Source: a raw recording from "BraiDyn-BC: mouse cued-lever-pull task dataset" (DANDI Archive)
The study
A public collection relating cortex-wide calcium activity to behaviour while 25 water-restricted, head-fixed mice learn over 15 sessions to pull a lever after a tone for water. The same mice were also imaged at rest and, after training, under anaesthesia with sensory stimuli.

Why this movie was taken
It is an awake resting-state recording before the first training day (male VG1-GC#78, VGluT1-Cre::Ai162, 196 days old), with no tones or rewards and the lever free to pull. GCaMP6s in excitatory neurons reports population calcium, not single cells, through the intact skull. Olfactory bulbs are at top, visual cortex at bottom, left hemisphere on the left. Left panel: blue-excited fluorescence, fixed contrast. Right panel: blue minus violet dF/F (brighter = more active; some blood-flow signal may remain on vessels), against each pixel's 25th percentile in this clip, from -7.7% (black) to +38.1% (white). Each of 199 frames averages 9 raw frames (about 0.3 s), so faster changes are blurred; the clip is a 0-59.4 s excerpt. Scale not recorded. No pulls or licks were detected; the load sensor read above average body movement at about 18-28, 30-34 and 44-48 s. The clip was not chosen for its content and may be uneventful.

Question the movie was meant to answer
How does activity across the dorsal cortex vary over time at rest, and does it relate to body movement?

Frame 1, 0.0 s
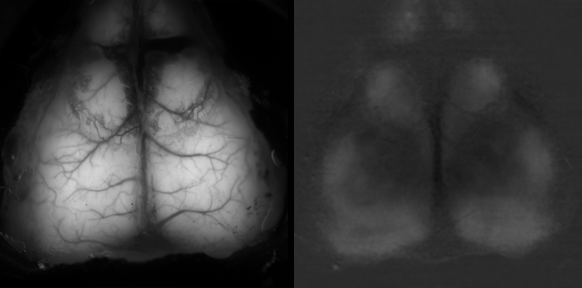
The dorsal cortex of an awake mouse is filmed through the intact skull, from the olfactory bulbs through frontal and motor areas to the somatosensory and, at the back, visual cortex. Excitatory neurons carry GCaMP6s, which brightens when spiking and synaptic input let calcium in. Each pixel pools many cells and their processes, probably weighted toward the upper layers, and the sensor's slow decay smooths rapid firing. Thalamic input, corticocortical and callosal connections, and arousal-linked neuromodulators normally coordinate these areas, so activity at rest tends to wax and wane in mirror-image patterns. With no tone or reward, the recording asks how this internally driven activity varies and whether it follows body movement.

The cortex starts in a modest, regionally divided state. Frontal, far lateral and posterior, largely visual, areas sit slightly above their low reference in both hemispheres, while the central territory, probably limb and trunk somatosensory cortex with adjoining motor cortex, is at or just below it. The near symmetry suggests shared drive across the hemispheres. The olfactory bulbs are also mildly raised, the left more clearly, perhaps reflecting sniffing or odour input. The dark midline is the blood-filled sagittal sinus, so its signal should not be read as neuronal silence.

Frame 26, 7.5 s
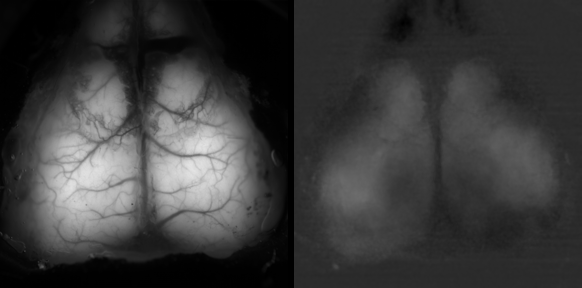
The resting cortex passes through several activity patterns in under eight seconds, each recruiting matching areas of both hemispheres. The central territory, quiet at the start, switches on from 0.6 s, the left slightly ahead, and becomes the most active region by 1.2-2.4 s, probably limb and trunk somatosensory cortex with adjoining motor cortex, while frontal areas fall below reference. By 3.6 s excitatory activity is low nearly everywhere. Anterolateral frontal cortex then leads a rebound from 3.9 s that peaks near 20% at 4.8 s and broadens through motor and lateral somatosensory cortex. By 7.5 s the strongest signal lies in posterolateral cortex, probably the whisker barrel field, which responds at a similar position when this mouse's whiskers are stimulated in another session.

This front-to-back shift could be a travelling wave through corticocortical connections or sequential thalamic drive; callosal links or shared inputs would keep the hemispheres matched. The load sensor flags no above-average movement here, so large body movements are not needed. It does sit close to its average during the first 4 s, so small limb movements could feed the central activation, and whisking or facial movement could contribute later. The olfactory bulbs, especially the left, slip below reference as cortex falls at 3.3-3.6 s and stay low while frontal cortex rebounds, so they do not simply follow cortex.

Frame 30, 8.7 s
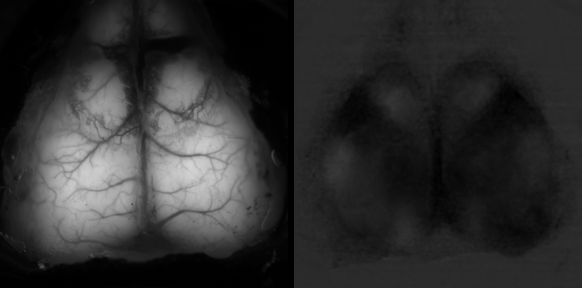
Frontal-motor and posterolateral, probably whisker-related, cortex surge together and then quieten across both hemispheres within about a second. By 7.8 s both territories brighten sharply in mirror image while the central territory stays low, so the drive is selective and probably comes through linked whisker sensory and motor circuits. This renewed frontal activity means the earlier front-to-back shift was not a simple one-way wave.

The signal weakens by 8.1 s, and by 8.7 s most of the cortex lies below reference, lowest along the anterolateral margin, with weak frontal and lateral remnants. Given GCaMP6s's slow decay, excitatory firing probably dropped abruptly soon after the peak, through lost thalamic or recurrent drive or through inhibition from unlabelled interneurons. Delayed blood-volume absorption, if incompletely corrected, could deepen the trough.

The left olfactory bulb recovers toward reference as cortex falls, again out of step. The load sensor flags no above-average movement, though unmeasured whisking remains possible.

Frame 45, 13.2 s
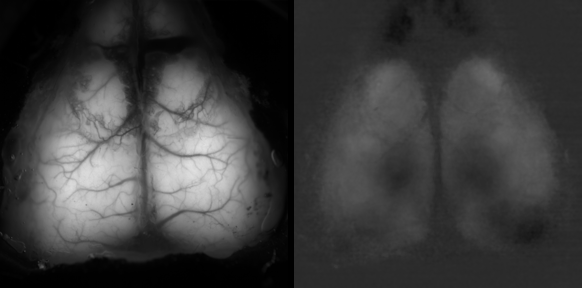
The cortex leaves its trough through two different patterns: a brief midline pairing, then two frontal and lateral bursts. At 9.6 s, medial frontal cortex and posterior midline, probably retrosplenial, cortex become active in both hemispheres while visual areas fall well below reference. Anterior cingulate and retrosplenial cortex are functionally coupled in resting awake rats (PMC3220684), so this may be a brief switch into a comparable network. Reduced thalamic drive or local inhibition could lower visual firing, though residual blood signal could deepen the dip.

By 10.2 s only small frontal foci remain. Frontal-motor and lateral somatosensory cortex then rise sharply at 10.5 s, fade by 11.1 s, and rise again into a longer activation, with anterolateral hotspots, perhaps forelimb or orofacial, at 11.7-12.6 s. By 13.2 s these hotspots soften as activity spreads backward and visual cortex largely recovers, leaving the central territory and a right posterolateral patch low.

The olfactory bulbs stay below reference during these bursts, again diverging from cortex. Above-average body movement is still not flagged, so neither burst requires it.

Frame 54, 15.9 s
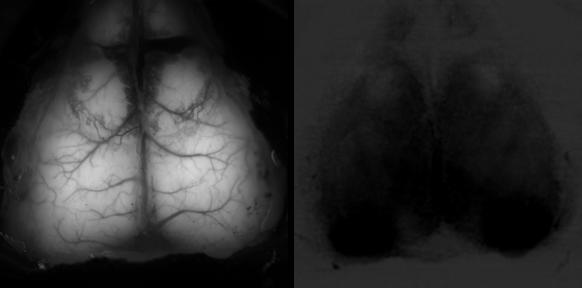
The cortex steps down into its deepest trough so far, with one partial rebound on the way, while visual cortex is again selectively suppressed in both hemispheres. By 13.8 s the broad activation has collapsed, ending visual cortex's brief recovery. Frontal-motor and lateral somatosensory areas rebound at 14.1-14.4 s, joined by a posterior midline, probably retrosplenial, band, again suggesting frontal-retrosplenial coupling. Visual areas do not join in, so their low state is not just part of the global decline. Weaker thalamic drive or local inhibition could hold them down; residual blood signal could exaggerate the depth, though the mirror-image, area-like patches, dim in the uncorrected fluorescence too, favour a neural contribution.

Activity then contracts to anterolateral frontal foci at 15.6 s, and by 15.9 s nearly all cortex lies below reference, probably as shared excitatory drive fades. The olfactory bulbs drift back to reference by 14.7-15.6 s, out of step with the declining cortex, then dip slightly with it at 15.9 s. Above-average movement is not flagged until about 18 s, so this trough precedes it, but that order alone does not link them.

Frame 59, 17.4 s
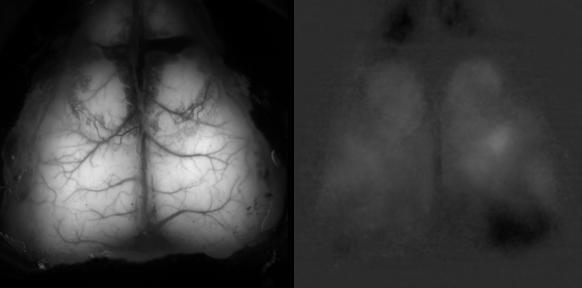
The cortex climbs out of its trough within about 1.5 s, front and sides first, and the hemispheres then diverge. By 16.5 s frontal-motor and lateral somatosensory areas rise on both sides; the lateral signal dips as anterolateral frontal foci peak at 16.8 s, then returns. By 17.4 s activity reaches the central territory, suggesting broad thalamic, recurrent or arousal-linked drive.

A focal peak then appears in right somatosensory cortex, about twice as strong as its left partner. It lies well in front of and medial to the barrel field, so it is probably forelimb cortex. Sensory input from the left forelimb is one possibility. Left visual cortex has almost recovered while the right stays suppressed, so shared drive cannot fully explain the visual low; local inhibition or unequal input probably contributes, though residual blood signal could too.

The olfactory bulbs sink again as cortex rises. This recovery precedes the movement flagged from about 18 s, so it could reflect preparation, arousal or small undetected movements, or just coincidence.

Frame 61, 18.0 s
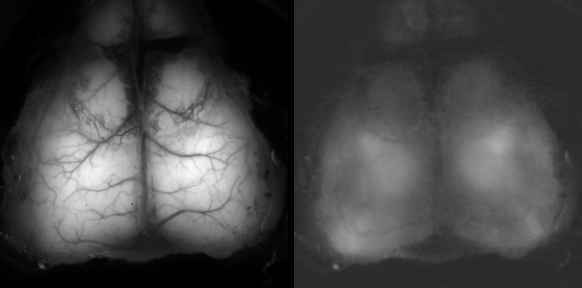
Somatosensory cortex now leads a broad activation that reaches nearly the whole dorsal cortex just as the load sensor begins to flag body movement. The right-sided focus strengthens and spreads back and inward through the probable limb and trunk territory by 17.7 s. The left counterpart is weaker at first but forms a similar bright domain by 18.0 s, so the earlier asymmetry was partly a lead by the right hemisphere. Callosal spread, or limb and trunk input arriving from one side before the other, could explain that lag.

Frontal cortex stays weakly active, at about 5%, while limb-trunk cortex climbs to 17%, so the pattern favours sensory areas, as expected if body feedback contributes. Visual cortex also escapes suppression, the left posterolateral margin first and the right by 18.0 s. The olfactory bulbs now rise with cortex, breaking their out-of-step pattern; arousal or sniffing could link them. The tissue stays in register through the onset, so the area-like domains reflect real activity rather than image shift. Because the focus began before 18 s, small earlier movements or preparation remain possible.

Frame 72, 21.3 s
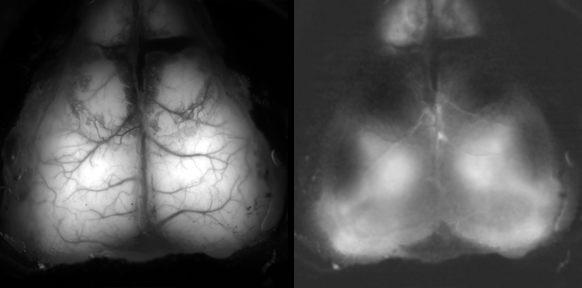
During the flagged movement, the cortex moves from a nearly global activation to a split state: limb-trunk somatosensory and posterior cortex are strongly active, while anterolateral frontal cortex falls to or slightly below reference and lateral somatosensory cortex, probably orofacial, stays only a few percent above it. Frontal activity collapses first, by 18.6 s. The limb-trunk domains fade to about 10% by 19.2 s, then rebuild in mirror image to their strongest level yet, about 30%, at 21.3 s. Body feedback through the thalamus probably drives them, while arousal may raise visual cortex, whose outer margins stay brightest. In voltage imaging of other mice, pupil-linked activity was broad across sensory-motor and visual cortex but near zero in lateral motor cortex (PMC11209646), so arousal may shape part of this split; local inhibition or withdrawn input could add to the frontal low.

The olfactory bulbs rise strongly from 19.2 s and stay high while frontal cortex is low, consistent with sniffing or arousal.

The midline sinus and its tributaries brighten from 19.2 s, with peaks at 20.1 and 21.0 s. The uncorrected fluorescence brightens there too, as expected if these veins hold less absorbing blood; draining veins lose blood early in locomotion in other mice (PMC11931294). This vascular signal may also distort tissue levels, but cannot easily explain the sharply bounded, bilateral limb-trunk domains.

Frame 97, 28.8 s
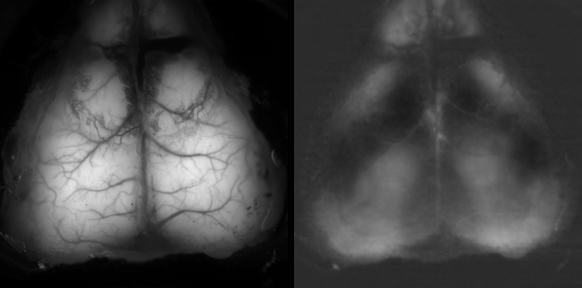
Limb-trunk somatosensory cortex stays strongly active through most of the flagged movement, then falls steeply as it ends. Its activity condenses into compact bilateral domains, probably hindlimb, that remain near 35% from 22.5 to 27.6 s. GCaMP6s decay alone is unlikely to sustain a signal this long, so the neurons probably kept firing, perhaps through continuing body feedback. The adjoining anterolateral domain, probably forelimb, is stronger on the right throughout; the left weakens from about 25 s while the right holds, which could reflect unequal forelimb movement or contact. The olfactory bulbs climb to a new peak near 26.7 s, consistent with sniffing or arousal.

Posterior, largely visual, cortex declines more gradually while anterolateral frontal cortex stays near reference. Between 27.6 and 28.8 s the limb-trunk domains drop to about a third of their level. Anterolateral frontal cortex activates on both sides at 28.2 s, before most of that drop, and again at 28.8 s, as medial frontal-motor and lateral somatosensory patches dip to or just below reference. Loss of body feedback could explain the limb decline; the frontal activation may mark a return to the earlier resting pattern or orofacial activity. Limb-trunk and posterior cortex and the bulbs weaken but remain raised, perhaps through lingering arousal.

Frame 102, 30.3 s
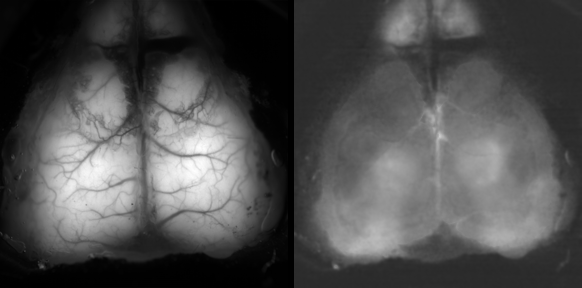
The cortex re-enters its movement-associated state, with frontal areas leading and limb-trunk somatosensory cortex following as the load sensor flags movement from about 30 s. The anterolateral frontal foci fade by 29.1 s, but by 29.4-29.7 s excitatory activity rises across frontal-motor cortex on both sides. By 30.0 s it has spread over most of the dorsal cortex. Lateral somatosensory, probably forelimb, cortex recovers last, the left later than the right, perhaps through unequal input or inhibition.

At 30.3 s frontal activity softens while mirror-image limb-trunk domains brighten, the right more compactly. The frontal lead is clearer here than at 18 s, when frontal activity was weak and right somatosensory cortex dominated from the start. It may reflect preparation or arousal, with body feedback then driving the sensory domains. Frontal bursts are also frequent without movement, however, so one preceding a movement could be chance.

The olfactory bulbs rise from 29.7 s, consistent with sniffing or arousal. The sinus and tributaries brighten too, so vascular signal may add to the broad rise.

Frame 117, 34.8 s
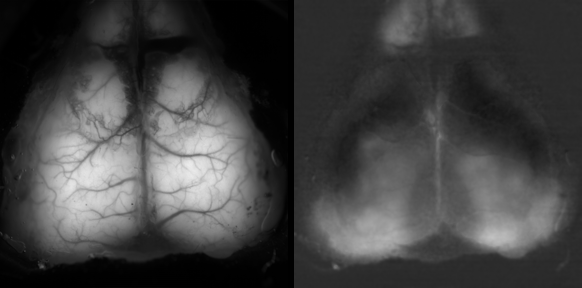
During the flagged movement, limb somatosensory cortex responds strongly again, its forelimb part more than before, then quietens as movement ends. Compact domains, probably hindlimb, brighten in both hemispheres by 31.2 s and reach about 34% by 31.5-32.4 s, slightly below their level in the first movement. The adjoining, probably forelimb, domain activates intensely only on the right at first, to about 35%. The left counterpart appears by 32.4 s, and by 33.3 s it outlasts the fading right one. This handover supports unequal, perhaps alternating, forelimb movement or contact feeding back through the thalamus, though limb motor commands could contribute. The uncorrected fluorescence brightens over the right focus too, supporting a real calcium rise.

Anterolateral frontal cortex falls to about reference as the limb domains rise, repeating the earlier split. The limb domains are already weakening by 33.3 s, and by 34.8 s they have largely faded while frontal and lateral areas dip just below reference, more widely on the right. The olfactory bulbs peak near 33.9 s, then drop by more than half within a second, along with limb cortex. Posterior, largely visual, cortex falls less and stays near 20%, consistent with arousal outlasting limb feedback.

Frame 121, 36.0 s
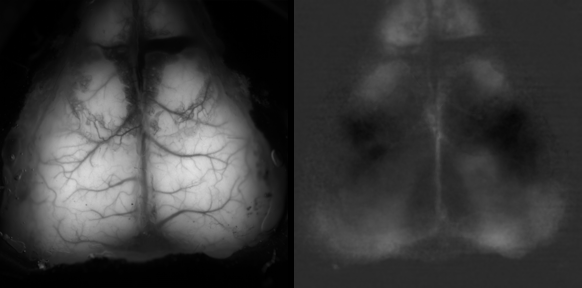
The cortex leaves its movement-associated state as limb-trunk and posterior excitation wanes and anterolateral frontal cortex switches on. The frontal low reverses within one frame: by 35.1 s both frontal areas and the anterior lateral margins are bright in mirror image. They dim by 35.7 s, then return at 36.0 s as compact foci. The speed and symmetry suggest a shared thalamic or callosally linked drive, arriving in bursts. A similar frontal switch followed the earlier movement, around 28 s, so it may be a recurring return to resting dynamics, although unmeasured orofacial movement could also cause it.

Limb-trunk activity fades more gradually, leaving only a weak right remnant, as expected if body feedback has ceased. Posterior, largely visual, cortex and the olfactory bulbs decline but stay raised, consistent with waning arousal. Behind the frontal foci, lateral sensorimotor patches, probably forelimb-orofacial, sink well below reference, more broadly on the right. Local inhibition or lost input could silence them; delayed blood-volume changes after the strong limb response could deepen the low.

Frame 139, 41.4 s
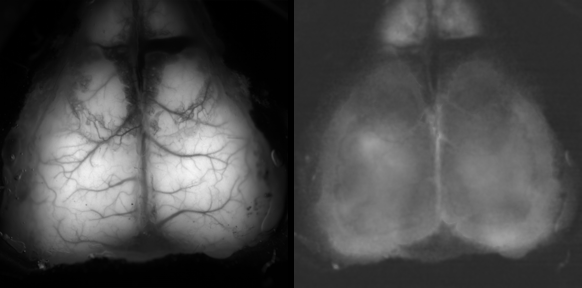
The cortex leaves its frontal-bursting state and, by 41.4 s, enters a broad, somatosensory-weighted activation resembling its movement state, though no above-average movement is flagged. The deep lateral sensorimotor lows largely fill in by 36.9 s, faster than blood volume usually recovers, which favours regained excitatory drive. Frontal and visual cortex then strengthen together by 38.7 s, unlike around 14 s, when visual cortex stayed suppressed; lingering arousal could explain the difference. Between them, mirror-image posterolateral patches, at the probable whisker barrel field, dip to or just below reference at 38.7-39.6 s and ease by 39.9 s, perhaps through local inhibition or reduced thalamic input.

A left somatosensory focus, probably forelimb, emerges from 39.9 s. By 41.4 s it is brighter, at about twice its right partner, activity covers both hemispheres, frontal cortex has softened, and the olfactory bulbs rise. The load sensor climbs back to its average, its highest value between the flagged episodes, so a small right-forelimb movement with arousal or sniffing is plausible. The sinus brightens too, so vascular signal may add to the broad rise.

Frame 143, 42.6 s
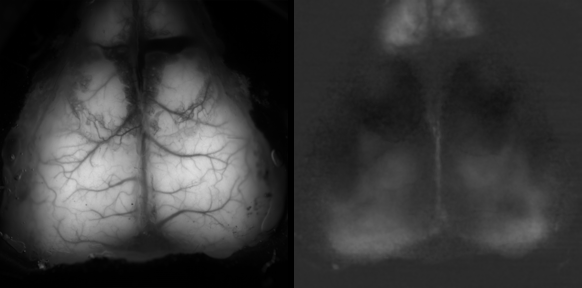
The broad activation collapses from front to back within about a second, leaving visual cortex and the olfactory bulbs as the main active regions. Frontal cortex fades first, at 41.7 s, while limb-trunk somatosensory cortex holds its level in both hemispheres, and by 42.0 s anterolateral frontal cortex lies at or just below reference. This brief opposition resembles the split seen during flagged movement, so it does not require movement above the sensor's average. Weak body feedback could briefly sustain the limb domains while local inhibition or lost input quiets frontal cortex.

Lateral somatosensory cortex falls next, the left ahead of the right, and the left forelimb focus fades. By 42.6 s only weak limb-trunk activity remains, so any feedback was probably short-lived. Posterior, largely visual, cortex and the bulbs decline more slowly, consistent with lingering arousal or sniffing. The sinus signal also weakens, so fading vascular signal may contribute, but the staggered, area-like decline favours falling excitatory activity.

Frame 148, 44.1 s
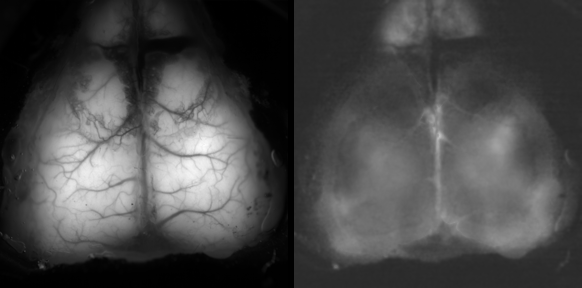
The cortex re-enters its movement-associated state for a third time, with frontal areas leading and limb somatosensory cortex following, as at 30 s. Limb-trunk activity first fades and the frontal-motor and lateral lows deepen through 43.2 s, leaving posterolateral visual patches and the olfactory bulbs raised. By 43.5 s anterolateral frontal cortex switches on in mirror image, and by 43.8 s excitation covers most of both hemispheres.

As the sensor begins to flag movement, at about 44 s, frontal activity recedes while limb-trunk domains brighten and a right focus, probably forelimb, dominates. The repeated order is consistent with preparation or arousal followed by body feedback, but frontal bursts are common at rest and the approximate sensor timing cannot exclude small earlier movements. The right bias again suggests unequal limb input, or a standing difference between the hemispheres.

Visual cortex and the bulbs recover too, consistent with arousal or sniffing. The sinus and tributaries brighten abruptly at 43.8 s, in the uncorrected fluorescence as well. The tissue stays in register, so these veins probably lose absorbing blood as movement begins, as draining veins do early in locomotion in other mice (PMC11931294).

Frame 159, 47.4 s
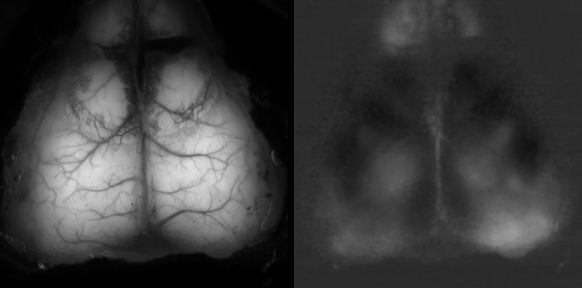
Limb somatosensory cortex drives the third movement response, then falls to about a quarter of its peak as the flagged movement ends. The right focus, probably forelimb, peaks first, by 44.7 s, with a weaker left partner. Mirror-image domains, probably hindlimb, build more slowly and stay strong through 46.8 s, probably through sustained body feedback. Anterolateral frontal cortex sinks to about reference on both sides as they build, repeating the movement-linked split.

Between 46.8 and 47.4 s the limb domains collapse to a weak remnant, frontal and lateral somatosensory areas drop below reference, and posterior midline, probably retrosplenial, cortex returns to it. Firing probably fell sharply as limb input waned. The uncorrected fluorescence dims too, but increased blood absorption could contribute.

Visual cortex splits: the right stays bright while the left fades, in the uncorrected fluorescence as well, so arousal alone cannot explain its persistence; unequal visual input or local inhibition might. The olfactory bulbs drop with limb cortex, as they did around 34.8 s, but stay somewhat raised.

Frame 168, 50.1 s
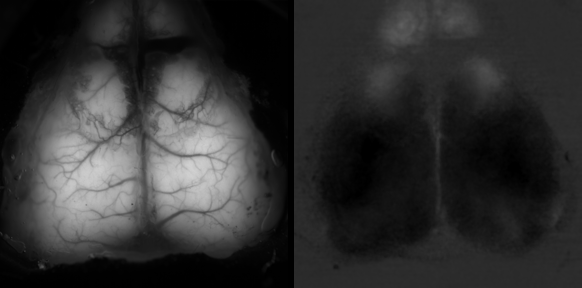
The cortex returns to its frontal-bursting state as movement ends, the third time this switch has followed flagged movement. Anterolateral frontal cortex turns on in mirror image at 48.0 s, as the limb domains reach reference, and weakens by 48.3-48.6 s. A much stronger burst at 48.9 s, above 25%, runs back along both anterolateral margins, probably orofacial sensorimotor cortex, then shrinks to frontal foci by 49.8 s. A shared thalamic or callosally linked drive released as limb feedback wanes could explain it. Because such bursts are also frequent in the movement-free periods, this may simply be the resting pattern resuming; secondary motor cortex also rises as other mice stop walking spontaneously (PMC10120783). Unmeasured orofacial movement remains possible.

The lateral sensorimotor lows partly fill during the burst and deepen again within 0.9 s, too fast for blood volume alone, so excitatory drive probably returned briefly. By 50.1 s nearly all cortex behind the frontal foci is below reference. Visual cortex joins the low, its right-sided remnant lasting until about 49.8 s, consistent with waning arousal. The olfactory bulbs stay mildly raised.

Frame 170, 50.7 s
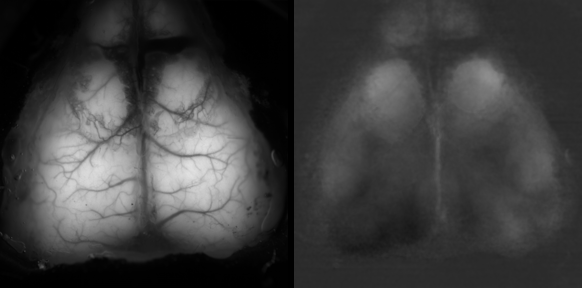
The cortex escapes its post-movement trough in about half a second, as the frontal burst grows into a broader frontal and lateral activation. Excitatory activity first strengthens in both anterolateral frontal foci at 50.4 s, while the deep lows behind them rise almost to reference. By 50.7 s it fills frontal-motor cortex and extends back along both lateral margins, probably orofacial and whisker somatosensory cortex, leaving the central limb-trunk territory only near reference. The speed and mirror symmetry again favour a shared thalamic or callosally linked drive, and the lateral extension probably reflects linked sensorimotor circuits. Unmeasured whisking or orofacial movement could engage the same areas.

Visual cortex splits once more: the right becomes moderately active, while the left partly recovers and then stays at or below reference. This repeats the right bias of 47.4 s, so unequal visual input or local inhibition probably contributes. The olfactory bulbs hold steady, about 5-6% above reference, through both the trough and the recovery, so they follow neither. No above-average movement is flagged.

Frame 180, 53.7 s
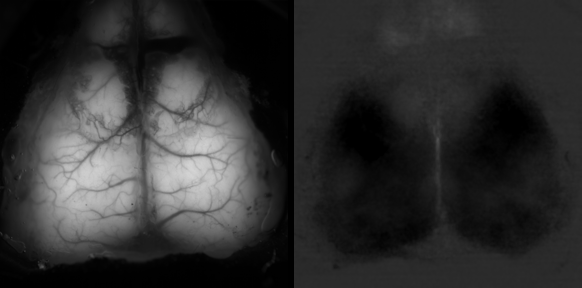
The cortex passes through a chain of brief, mirror-image network states and ends in a trough among the deepest of the clip so far, with no above-average movement flagged. The frontal and lateral activation first peaks at 51.0 s, above 20% in frontal cortex and strong over the probable barrel fields, then weakens as visual cortex joins by 51.3 s, the left after the right. By 51.6 s most excitation has collapsed, sparing posterolateral visual cortex, stronger on the right, and small anterolateral frontal foci, which re-strengthen slightly at 52.2 s as visual cortex begins to fade.

At 52.8 s activity shifts to medial frontal and posterior midline, probably retrosplenial, cortex, with weak lateral patches at the barrel field. The midline pairing resembles 9.6 s, supporting a recurring frontal-retrosplenial state, but medial frontal and barrel cortex also respond together when this mouse's whiskers are stimulated in another session, so whisker circuits may contribute. It fades until, at 53.7 s, nearly all cortex lies below reference, lowest anterolaterally. The uncorrected fluorescence dims too, so excitatory firing probably fell through lost shared drive or inhibition, though blood absorption may contribute.

The olfactory bulbs drift down slowly, without following these rapid cortical switches.

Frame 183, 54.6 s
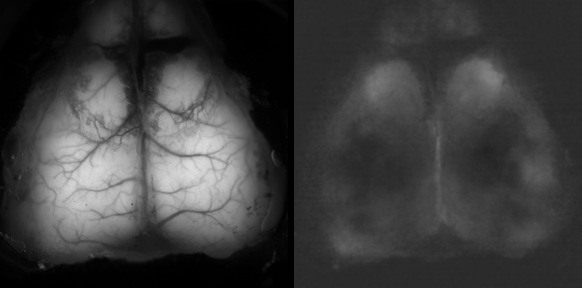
The cortex climbs out of its trough within about a second, passing from a frontal-retrosplenial state into anterolateral frontal activation. By 54.0 s frontal-motor cortex, reaching toward the midline, becomes active in mirror image with a weaker posterior midline, probably retrosplenial, band and faint lateral, probably whisker, patches, while visual cortex stays low. This is the pattern seen just before the trough, so the same network probably re-engaged when shared thalamic or recurrent drive returned.

By 54.6 s the frontal peak has moved to the anterolateral foci, and a right lateral patch at the probable barrel field outshines its left partner, perhaps through unequal whisker input. Between frontal and lateral areas, the sensorimotor lows rise quickly but reach only about reference, so the recovery is selective.

Visual cortex joins later, with its left posterolateral margin leading and brightest, so the earlier right bias is not fixed. The olfactory bulbs change little. With no above-average movement flagged, internal drive or unmeasured facial movement could explain the rebound.

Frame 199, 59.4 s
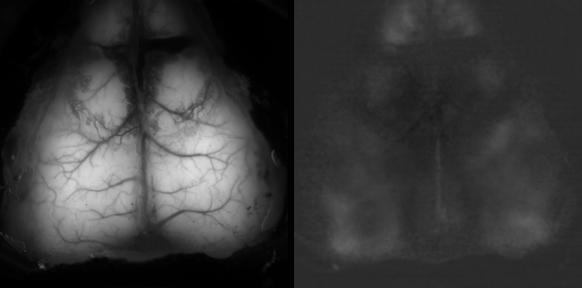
The cortex leaves frontal bursting for a brief movement-like state, although no above-average movement is flagged. Anterolateral frontal foci persist through 56.4 s while visual cortex sinks, the right later than the left, which falls deepest at 56.1 s. Excitation then spreads broadly at 56.7 s, and by 57.0 s limb-trunk somatosensory and visual cortex are active at about 10% in both hemispheres, frontal cortex is near reference and the olfactory bulbs rise modestly. Small limb movements with arousal or sniffing could produce this, as could internal drive; the load sensor shows no increase. The left visual reversal within 0.6 s is too fast for blood volume alone.

By 57.9 s excitation collapses across frontal and sensorimotor areas, leaving mirror-image visual domains, probably through separate thalamic drive or lingering arousal. At 58.2-58.5 s posterior midline, probably retrosplenial, cortex activates with only faint anterolateral frontal foci, so it does not need strong medial frontal pairing. A second, weak broad rise follows at 58.8-59.1 s, brightest at the probable right forelimb focus, and is fading as the clip ends. Flagged movement thus accompanies the strongest, longest limb responses, but similar network states also arise without it.

